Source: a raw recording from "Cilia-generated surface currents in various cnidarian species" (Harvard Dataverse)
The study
Live cnidarians of many groups (corals, anemones, corallimorpharians, zoanthids, octocorals, hydrozoans, scyphozoans, cubozoans, a staurozoan) were filmed after a concentrated suspension of fluorescent beads was applied, to trace any water movement along the body surface, with cilia-generated currents as the interest. Usually three specimens or colonies per species; no treatments or controls are recorded.

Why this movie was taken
It records Aiptasiogeton sp. specimen #1, a sea anemone (solitary polyp with tentacles around an oral disc), with 63-75 µm beads. Magnified colour-camera video under red fluorescence lighting: beads are bright dots, clumps or clouds, and discs when out of focus. Tissue tint depends on lighting; no tissue stain is recorded and cilia are not labelled. Orientation and time of bead application are unknown. The round black border is the edge of the optics. 254 frames, 0.1001 s apart, 0.0 to 25.3 s, taking 29.97 frames/s as real time; one frame in 3 kept, shrunk 1.50x, margins cropped. About 12 µm/pixel (inferred). Beads may also move by sinking, leftover flow or the animal's movements, and can stick in mucus; whole-view shifts and focus or brightness changes can come from the camera or operator.

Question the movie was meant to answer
Do beads move along the animal's surface, and if so where, in which direction and how fast?

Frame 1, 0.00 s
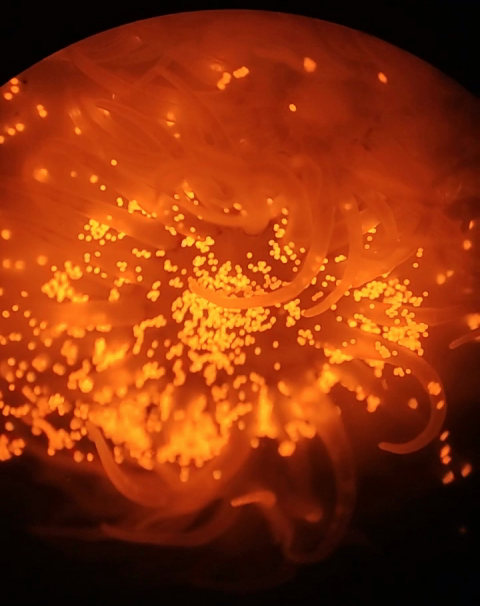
The polyp, a solitary *Aiptasiogeton*, appears to be open, with its oral disc facing the viewer and slender tentacles arching outward and back over it. None is shortened to a stub, so the animal does not look strongly contracted. The mouth probably lies near the disc centre, but beads and a tentacle lying across that region hide it.

In sea anemones generally, the epidermis is a ciliated, mucus-secreting sheet. Its cilia can drive water and mucus outward to shed debris or toward the mouth to move food, while muscles bend the tentacles and reshape the disc. The beads, at 63-75 µm, are far larger than a cilium is long, so they report the combined push of many ciliated cells, along with gravity, leftover flow and muscle movement.

At present the disc carries a heavy load: single beads and short chains are scattered across it, with a dense patch near the centre and thick heaps toward the margin among the tentacle bases. Many tentacle shafts are nearly bare. The clumping suggests mucus binding, though settling from a dense suspension could also produce it. Outward clearance could have built the marginal heaps, but so could the way the beads landed; only coherent bead movement relative to the tissue can separate these.

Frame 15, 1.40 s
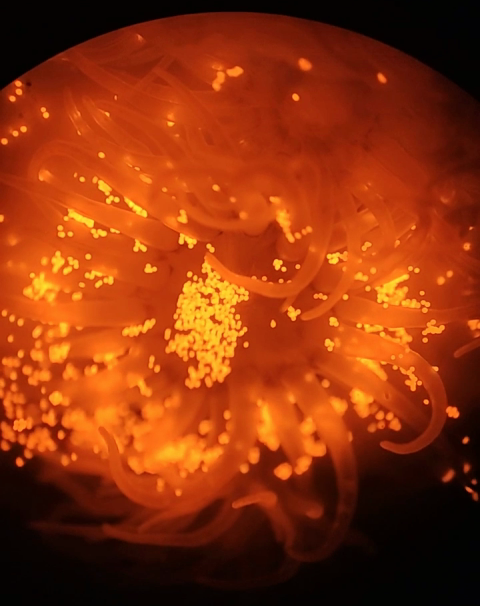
The oral disc is being swept outward over most of its area, probably by its ciliated epidermis. In 1.4 s most loose beads between the central patch and the tentacles leave, exposing a nearly bare ring, and beads farther out shift toward the margin on several sides, many lining up in streaks along or between the tentacle bases. Outer beads typically travel 0.2-0.4 mm, or about 0.2-0.3 mm/s, and the fastest over 0.5 mm, while many tentacle shafts barely move. Opposite directions on opposite sides argue against one sideways current. Beads sliding off a domed disc remain possible, as does a puff left from bead application, since a downward jet also spreads radially.

The central patch is being packed rather than simply stripped. On its flank away from the heaviest heaps, beads travel inward, across the disc centre, at about 0.15-0.2 mm/s and close up on slower beads ahead, leaving the patch compact and sharp-edged. Only slightly farther out on that flank, beads run the opposite way at 0.2-0.4 mm/s, so the flow divide seems to lie roughly half a millimetre to one side of the disc centre. Mucus may bind the packed beads; nothing shows them being swallowed. A tentacle lying across the patch swings its tip about 0.3 mm to the patch edge, too local to explain the clearing all around.

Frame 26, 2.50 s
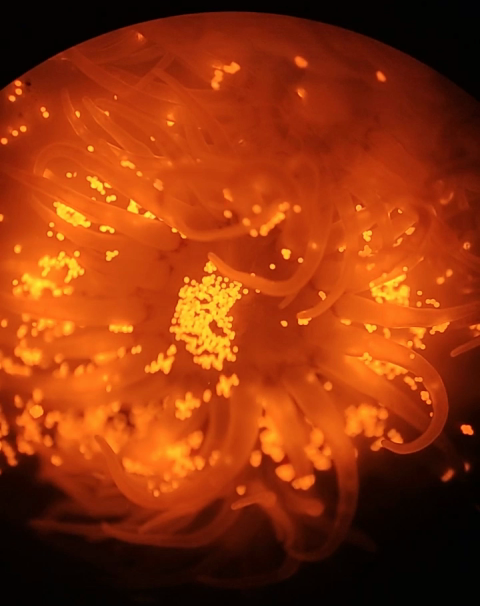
The oral disc keeps clearing itself, and the central raft of beads is now being taken apart from its edges. Clumps of several beads detach on the side facing the heavily loaded margin and fan out along diverging paths toward the tentacle bases. Two of them speed up from about 0.3 to 0.4-0.45 mm/s as they leave, and a third lags at 0.1-0.25 mm/s, while the rest of the raft hardly shifts.

A short chain already near a tentacle base also moves outward, at roughly 0.2 mm/s. Across the disc, scattered beads creep toward the opposite margin. Beads already among the tentacles are slowing, from about 0.2 to nearer 0.1 mm/s, although the clumps leaving the disc are not. Lodging between tentacles could explain this, or a flow left from bead application may be dying away and exposing the animal's own transport. Sliding down a domed disc remains possible.

The clumps travel as units, so the beads are probably stuck together by mucus, which breaks where the outward pull exceeds its hold. A gap inside the raft also widens, as expected if the raft is being stretched, though beads could be lost beneath it.

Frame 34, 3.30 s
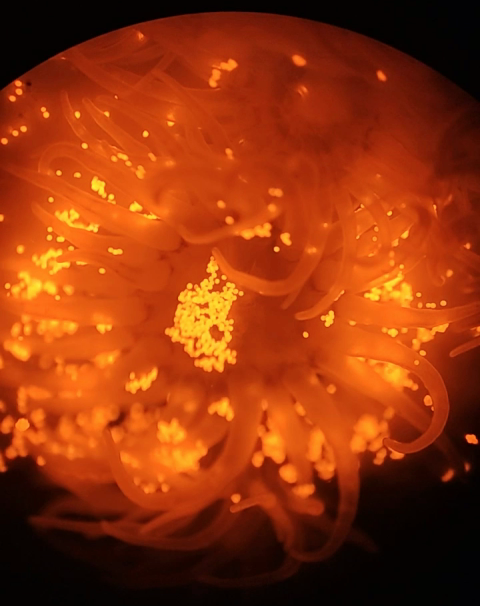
The disc's outward transport continues on several sides, and the clumps freed earlier pull farther from the raft. On the heavily loaded side, three clumps keep moving toward the tentacle bases along diverging paths, each covering about 0.25-0.37 mm in 0.8 s (roughly 0.3-0.45 mm/s), much as when they broke away. A chain on another sector moves outward at about 0.2 mm/s, and beads beyond the raft on the side opposite the heaps move outward more slowly still. One shared leftover current is therefore a poor explanation for these departures. Beads already lodged among the tentacles, in contrast, have mostly slowed to under 0.1 mm/s. Some outgoing clumps blur as they travel, so the surface may slope away from focus, and gravity could be helping the cilia.

The raft itself sheds no new large clump and stays nearly in place, its edge bulging only slightly, so cohesion or weak central flow probably still holds it. Near an arching tentacle, a chain of beads shifts sideways and bunches instead of leaving, perhaps caught or deflected there. At the loaded margin, a tentacle tip bends slightly and the neighbouring heap changes shape, so muscle movement may be rearranging beads locally.

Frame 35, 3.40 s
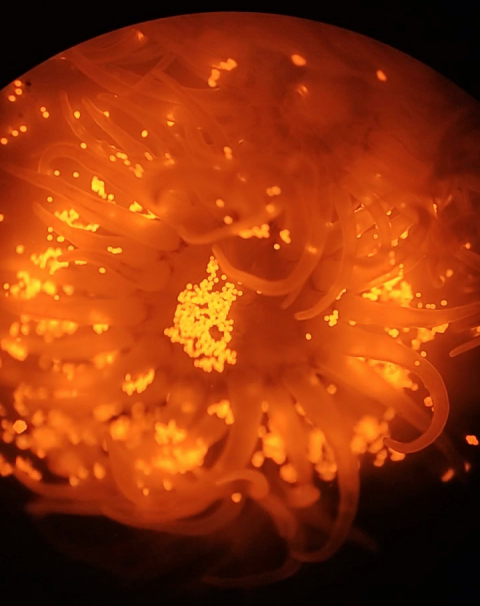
Several tentacles on the heavily loaded side flex abruptly, so muscle probably now joins surface transport in moving beads. Near the outer margin, shafts swing about 0.2-0.4 mm toward the disc in 0.1 s, or roughly 2-4 mm/s, and a short curled tentacle changes its bend. The raft and most tentacles elsewhere barely move, so this is a local movement of the animal rather than a shift of the whole view. In sea anemones, longitudinal muscle in the tentacle epidermis, coordinated by the nerve net, drives such bends; bead contact is a possible trigger, but a crossed tentacle slipping free under tension could look the same.

The neighbouring heap is rearranged at the same moment: some beads shift or blur, and others come into view beside the moving shafts. Such marginal bead movement should not be counted as ciliary speed. Away from the flexing tentacles, clumps still creep outward by about 0.03-0.06 mm, in keeping with their earlier 0.3-0.5 mm/s, so the outward sweep continues independently of this flexing.

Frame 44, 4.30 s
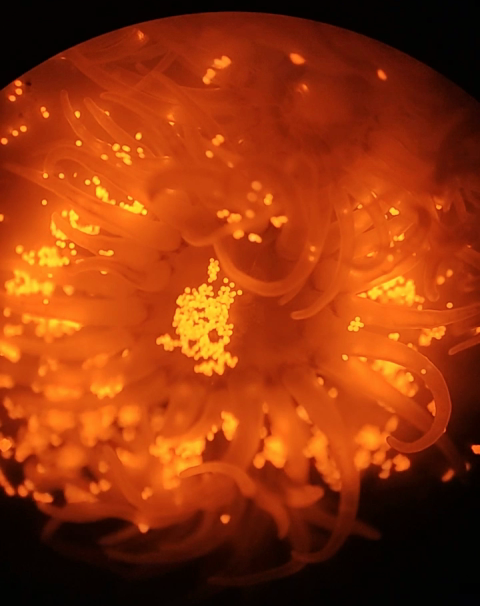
The outward sweep continues while the tentacles on the heavily loaded side complete their bending and then settle. The short curled tentacle straightens about 0.45 mm over the neighbouring heap, mostly within the first 0.3-0.4 s before slowing. Outer shafts that were bundled fan apart over a longer period. Muscle probably drives both movements. The heap deforms and dark gaps open in it, so the tentacles may be pushing beads about, but no bead is seen being carried to the mouth.

On quieter tissue, a clump on the loaded side travels about 0.4 mm outward (0.45 mm/s), while across the disc a small cluster moves at about 0.3 mm/s and a lone bead at about 0.55 mm/s. The central raft stays put but is drawn into a protruding arm on one side, and its opposite end thins to a short chain, as if mucus were yielding to diverging pulls. The beads bunched by the arching tentacle now loosen and begin to spread outward at 0.1-0.4 mm/s.

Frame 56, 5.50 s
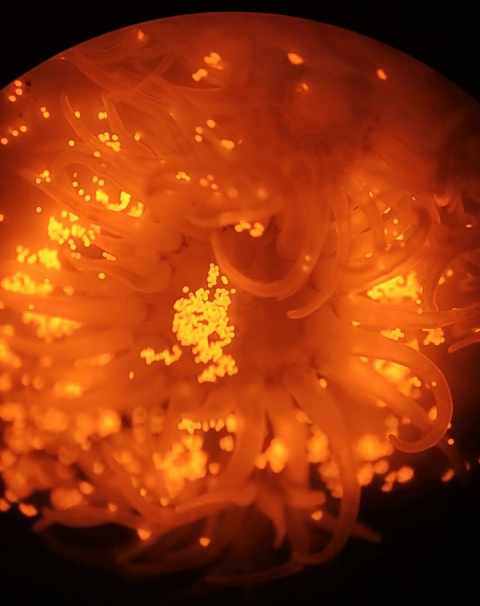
The outward sweep continues, and the raft now yields at its protruding arm. The arm's tip creeps about 0.27 mm outward, speeding up from about 0.2 to 0.3 mm/s as its neck thins almost to breaking. A single bead released beside it runs ahead at roughly 0.5 mm/s. That contrast supports a mucus tether: the free bead follows the surface flow, or slides, while the bound chain is held back. Across the disc, a clump passes between tentacles at about 0.4 mm/s, so transport persists on both sides.

Tentacles also redirect traffic. Beside the arching tentacle, some beads escape outward, but others bunch again along a shaft. At the loaded margin, a clump is drawn out into a row across the tentacle bases, probably held by mucus or caught there. The formerly curled tentacle swings roughly 0.4 mm away from the heap, so it had not fully settled; muscle probably drives this, and the heap largely stays behind.

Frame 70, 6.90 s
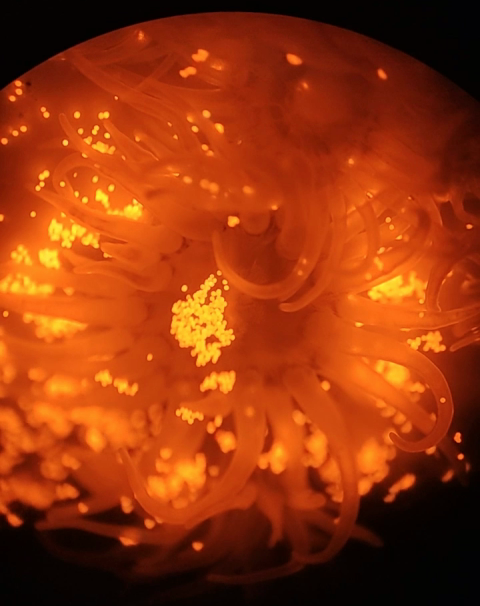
The tethers holding the raft have now broken, and the disc carries the pieces outward. The protruding arm separates early and travels about 0.6 mm in 1.4 s (0.35-0.5 mm/s), roughly twice its earlier speed, then splits in two. A single bead leaving the raft behind it moves at a similar speed, 0.4-0.5 mm/s. This strengthens the tether idea: mucus probably held the arm back, and once free it keeps pace with the surface flow, with gravity perhaps still helping.

A second lobe breaks away toward the loaded margin but gains only about 0.13 mm, so transport near the raft is slower there or something still holds it, such as mucus or a tentacle base. The main raft remains in place.

Across the disc, a small clump breaks up as it passes under or between tentacles. At the loaded margin, the row across the tentacle bases also comes apart. A tentacle there curves around the adjoining heap, which breaks into clumps and shifts slightly outward, so muscle movement may contribute to that change. No bead is visibly carried to the mouth.

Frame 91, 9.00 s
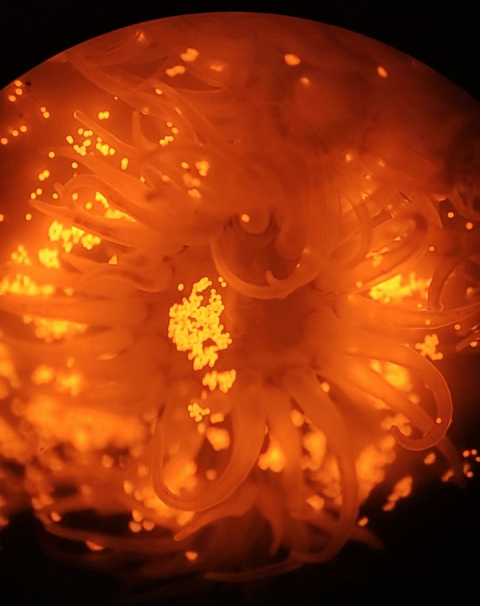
The disc's outward transport is now clearly uneven from sector to sector. The freed arm's two clumps travel another 0.6-0.7 mm along the tentacle bases, slowing from about 0.4 to 0.1-0.2 mm/s as they blur toward the margin. The single bead behind them covers about 1 mm, at 0.5 mm/s and then 0.4 mm/s, and draws level with the rear clump, so the clumps meet more drag, probably from mucus or the heap ahead.

The lobe that broke toward the loaded margin, however, does not move at all. A smaller clump beyond it bunches and shifts about 0.1 mm sideways, coming to rest beside a blunt tentacle end, where mucus, adhesion or weak flow may hold it. The main raft stays put and its thin end thickens into a lobe, so beads can also be drawn together.

Muscle probably bends the marginal tentacle, whose tip swings about 0.5 mm toward the disc. The heap in its curve shrinks and blurs while beads appear along its outer side, suggesting that beads slip beneath it. Across the disc, beads still filter outward between tentacles.

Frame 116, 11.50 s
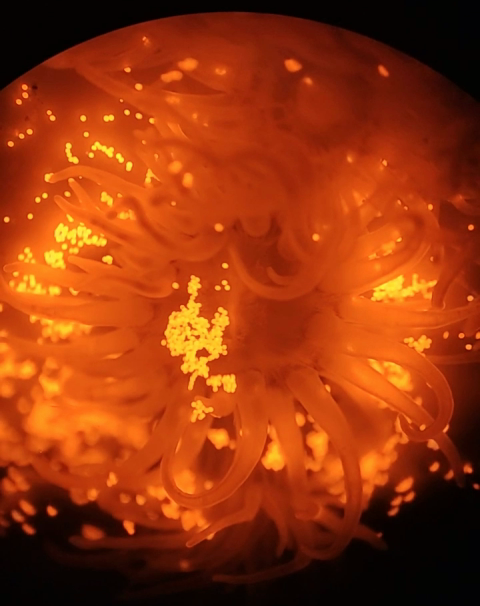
The central disc keeps pulling the raft apart, but export slows where beads meet the tentacles. The raft's body creeps only about 0.1 mm toward the loaded margin and grows a thin tail about 0.3 mm long, whose tip gathers speed to roughly 0.2 mm/s, while its opposite end draws out into a chain. This fits mucus stretching between diverging ciliary flows. The broken lobe and small clump ahead remain nearly stalled, so the tail closes up on them. The freed arm's clumps also slow to about 0.1 mm/s or less among the tentacles, and blur.

The animal is also disturbed. From about 9.8 to 11.2 s the whole specimen, with beads lying well outside it, is jolted repeatedly by some 0.02-0.03 mm, as if the dish were knocked. In the sector beyond the freed clumps several tentacles start to swing at that time, by up to about 0.7 mm. That is far more than the jolt, so muscle probably drives it and a response to the disturbance is possible. Neighbouring beads spread into chains, a motion that cannot be credited to cilia alone. An outer tentacle tip beyond the loaded margin withdraws about 0.3 mm.

More separate beads appear outside the crown, consistent with slow shedding over the edge, though sinking or uncovering could contribute.

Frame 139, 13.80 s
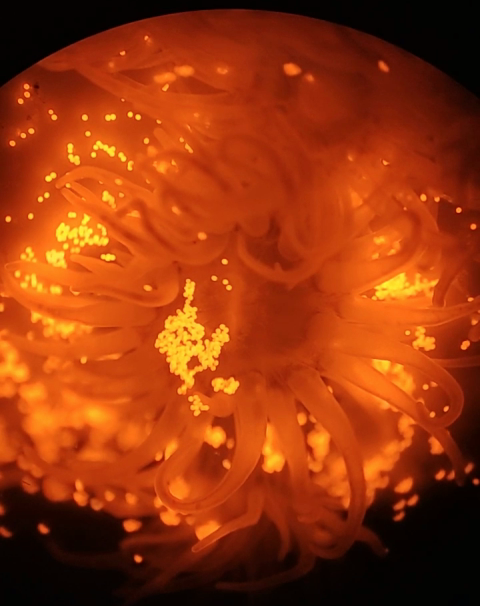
The disc's outward sweep snaps the raft's new tail. The tail's tip stretches outward at about 0.2-0.3 mm/s, the chain breaks free at about 12.3-12.6 s, and the freed piece then slips between tentacles at roughly 0.4 mm/s. It passes right beside the clump that has been stalled, so weak flow is a poor explanation for that stall. The clump sits against the blunt end of a tentacle pointing toward the viewer and is probably stuck to it by mucus or stinging-cell adhesion. The raft stays close to its old position, its small shift partly shared by nearby tentacles.

A single bead leaves another side of the raft and travels about 1 mm outward, at 0.5-0.55 mm/s before slowing to about 0.3 mm/s among the tentacles, as earlier clumps did. Its speed nearly matches that of beads on the clearing disc ten seconds earlier, so this transport has not decayed as a leftover flow should.

Below the crown, a small clump drifts about 0.4 mm away, consistent with shedding or sinking. A larger blurred clump moves about 0.5 mm back toward the heap as a tentacle there withdraws, probably carried by muscle action. Tentacles across the disc also rebend, so marginal movement remains mixed.

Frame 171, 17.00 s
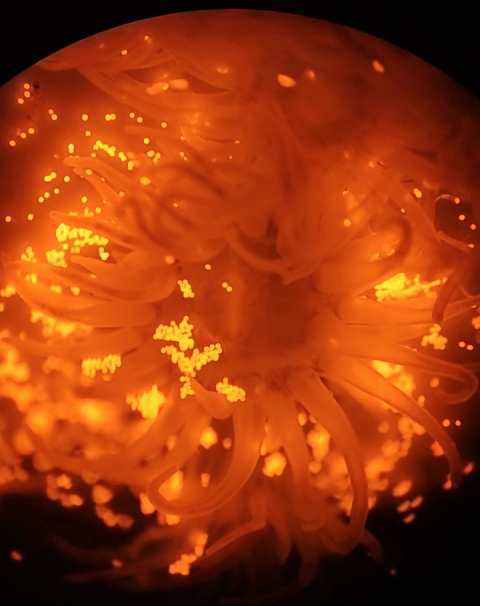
The disc's outward flow now breaks up the raft, roughly halving it. From about 14.3 s its edge draws out into two lobes on the loaded side, which detach at about 15.9-16.5 s as their necks thin. One then travels between tentacles at about 0.4 mm/s; the larger slides at about 0.3 mm/s and blurs, probably dropping from focus between tentacle bases. The chain at the opposite end has also separated, by about 15 s, but hardly moves, so breakage need not mean rapid export. Mucus probably yields gradually under diverging pulls.

What remains of the raft sits off-centre, toward the loaded side, on a now largely bare disc. A faint, pale, elongated feature near the disc centre has come into view beside a stationary bead pair and could be the mouth slit. The raft does not cover it, and no bead is seen entering it.

The long-stalled small clump shifts about 0.2 mm back toward the raft together with the tentacle end it rests on, which has extended into a tapered tip. This fits a clump stuck to the tentacle and moved by its muscle, not by surface flow. Outside the crown, clumps drift a few tenths of a millimetre, consistent with shedding, sinking or tentacle motion.

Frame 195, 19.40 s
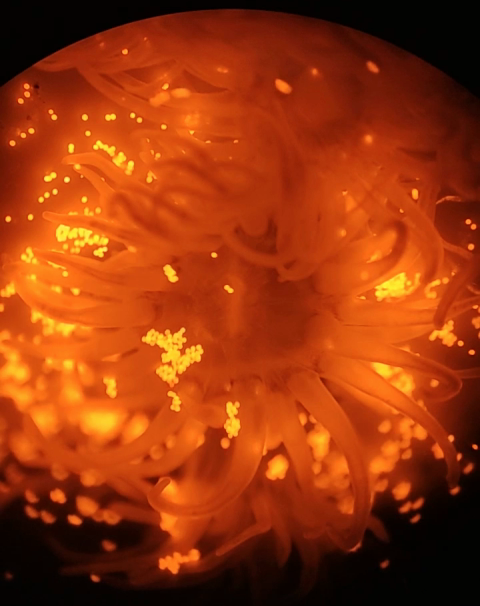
The disc's outward flow starts moving pieces that had hung back, while the remaining raft folds compact. One arm of it swings in about 0.3 mm toward the loaded side (roughly 0.1 mm/s), and the main body creeps only about 0.1 mm. A chain grows from the raft's edge, breaks off by 18.2 s, then turns sideways as it travels, speeding up from about 0.3 to 0.5 mm/s before slowing at the tentacles. That again fits a mucus tether giving way.

The chain left behind on the opposite side at last leaves, bunching and moving about 0.3 mm outward, slowly at first and mostly in the final second. So its detachment delayed export rather than failing to produce it. The bead pair beside the pale central feature does not move, as expected near a flow divide, though it could simply be stuck.

The lobe that had stalled at a tentacle base since it broke away pivots and slides about 0.3 mm along that base, reaching 0.2 mm/s. The two newer lobes keep moving outward at about 0.2-0.3 mm/s and blur, probably sinking between tentacles. The clump on the tentacle tip shifts back outward with the tip by nearly 0.2 mm, again a muscular movement. Outside the crown, clumps separate slightly; tentacle bending or settling may contribute.

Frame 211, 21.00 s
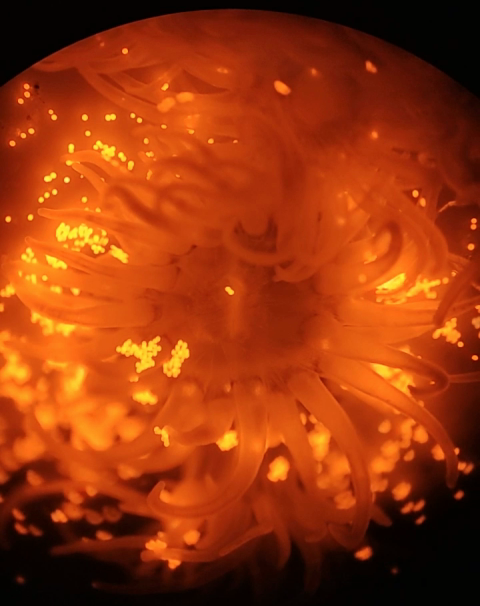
The disc's outward flow finally shifts the raft as a body and pulls it in two. The half nearer the loaded margin moves outward about 0.35 mm, accelerating from about 0.1 to 0.3 mm/s, while the inner half follows at only about 0.1 mm/s. That difference stretches the junction until a gap opens at about 20.5 s. The bead pair near the disc centre stays put, so this is transport over tissue rather than a shift of view. The raft's earlier creep has sped up, probably because it now lies farther from the flow divide and less mucus holds it.

A lobe shed first, by about 19.8 s, travels at about 0.3 mm/s. Across the disc, the previously delayed chain covers about 0.7 mm, slowing from about 0.5 to 0.4 mm/s as it lengthens between tentacles. A lone bead beside it vanishes at the tentacle bases, probably slipping beneath them.

The long-stationary small clump rides outward about 0.4 mm on a tentacle tip as that tentacle bends back (0.27 mm/s). Its stall therefore reflected adhesion to a tentacle, and its departure is muscular rather than ciliary. The inner disc is now almost clear. Outside the crown, a clump emerges past a tentacle tip, consistent with shedding.

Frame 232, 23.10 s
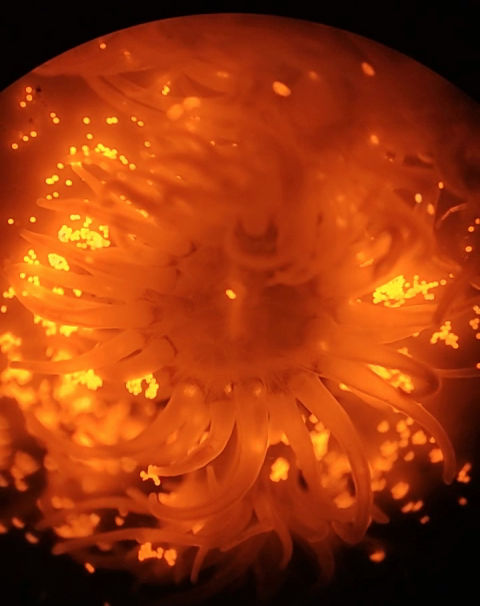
The disc's outward flow carries both halves of the raft off the inner disc and into the tentacle bases. The leading half travels about 0.75 mm at 0.3-0.4 mm/s and the trailing half about 0.5 mm, speeding up from under 0.1 to about 0.35 mm/s. The gap widens at first and then steadies as the trailing half catches the same speed, as expected if transport strengthens away from the centre; release from the broken mucus link may add to it. Both then pass along or beneath a tentacle, whose edge cuts off some beads from view. The central pair stays put apart from a small shift of the whole view, leaving the disc otherwise almost bare.

One tentacle carries the small clump, long stalled near the disc and still stuck at its tip, as it swings outward another 0.5 mm or so, and in doing so covers the lobe that had rested against its base. Muscle probably drives this, with mucus or stinging-cell adhesion holding the beads, so this movement is not ciliary. On the opposite side, shifting tentacles uncover a heap, which need not mean new arrivals.

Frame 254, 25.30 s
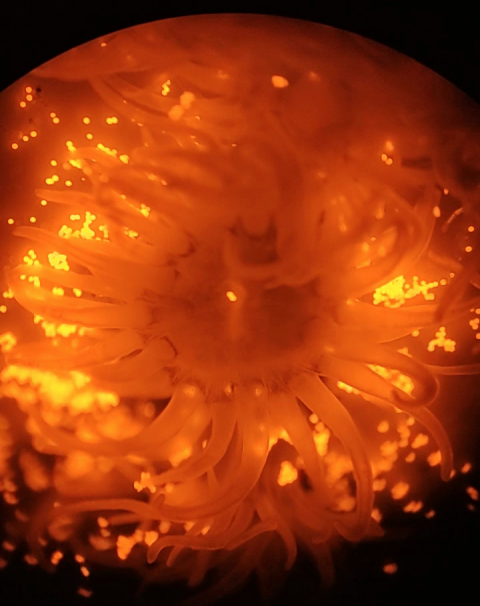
The disc's outward sweep has now delivered both raft halves to the marginal heap, where it loses its grip on them. The trailing half tears into two within about 0.4 s; one piece continues outward at roughly 0.4 mm/s, slowing to 0.2 mm/s and shrinking from view beside a tentacle, and the other moves at about 0.2-0.3 mm/s. The leading half slows to about 0.1 mm/s, blurs and merges with the heap, which becomes a brighter, more continuous bank, partly because defocused beads overlap. This directly supports clearance feeding the heaps, although the beads could also be sliding downhill.

The bead pair near the disc centre still has not moved, consistent with adhesion or weak central flow, and no bead is seen entering the mouth.

The clump on the tentacle tip stays attached as that tentacle comes nearly to rest. Farther out, a tentacle hooks across another clump, probably by muscle, while a different tentacle shifts over the heap on another side and hides some of it. Beads beyond the crown separate and drift at about 0.1-0.2 mm/s, compatible with shedding or sinking.

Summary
The anemone's oral disc behaves like an outward conveyor, probably driven by its ciliated epidermis, with mucus binding beads into rafts and muscle moving the tentacles. At 0 s beads cover the disc. By 1.4-3.4 s most loose beads have left for the margin on several sides, while some cross the disc centre and pack into a compact raft beside it.

The raft then erodes. Clumps peel off at 1.5-3.3 s, an arm separates between 5.5 and 6.9 s, a tail snaps at about 12.5 s and two lobes leave at about 16 s. Pieces usually stretch on a thin neck, then speed up once free. By 21 s the remaining raft moves as a body and splits, and by 25.3 s its halves have reached the tentacle bases, one merging with the marginal heap. The disc is nearly bare except for one bead pair.

Tentacles flex abruptly at 3.4 s and rebend later, locally rearranging heaps; some swing when the whole specimen is jolted at 9.8-11.2 s. Some beads drift beyond the crown. No bead is seen entering a mouth.

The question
Yes, beads move along the surface, and the movie answers direction and speed fairly clearly but the cause only partly. Transport runs from the central disc outward to and between the tentacle bases. Free beads and clumps travel at roughly 0.3-0.55 mm/s, slowing to 0.1-0.3 mm/s among the tentacles; the tethered raft creeps at 0.1 mm/s or less until it gives way. Speeds depend on the inferred scale and ignore surface slope.

The intervals 5.5-9.0 s and 21.0-25.3 s give the best tracks. A downward puff of bead suspension would also spread outward, and beads among the tentacles slow from about 0.2 to under 0.1 mm/s in the first 3 s, so leftover flow may help at first. Pieces leaving the disc still reach 0.3-0.5 mm/s up to 24 s, which leftover flow does not explain. A second specimen, filmed alike, still shows disc beads leaving in several directions after about 28 s, at up to 0.35 mm/s. Cilia are the likeliest driver, but sliding down a domed disc is not excluded. Arresting cilia, as done in a coral with orthovanadate [PMC7200650], would test this. Bead movement with tentacles should not count.

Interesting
1. The raft seems to yield like a viscoelastic sheet: necks thin for seconds, then pieces accelerate. Mucus may set clearance time more than ciliary speed does. The stretching and release are clear; mucus is moderately likely. Label mucus with a fluorescent lectin, or compare beads after a mucolytic that spares ciliary beating.

2. In the first second the flow divide lies about 0.5 mm to one side of the disc centre, so beads cross the centre. Later a bead pair stays motionless at the end of a faint elongated pale ridge that could be the mouth, while the raft passes outward. The early crossing is clear. Whether the pair marks a divide or is merely stuck is not. Track small tracers there, image the mouth, and repeat with food extract to see whether flow turns inward.

3. Not every stall is a failure of flow. One small clump stopped for more than ten seconds while a freed piece passed beside it at 12.4-13.3 s; it was stuck at a tentacle tip and finally rode outward on it at 19.4-23.1 s. Tentacles may thus remove waste that cilia cannot shift. The carrying is clear, its benefit speculative. Relax the muscles with magnesium, after checking that cilia still beat, and measure shedding.

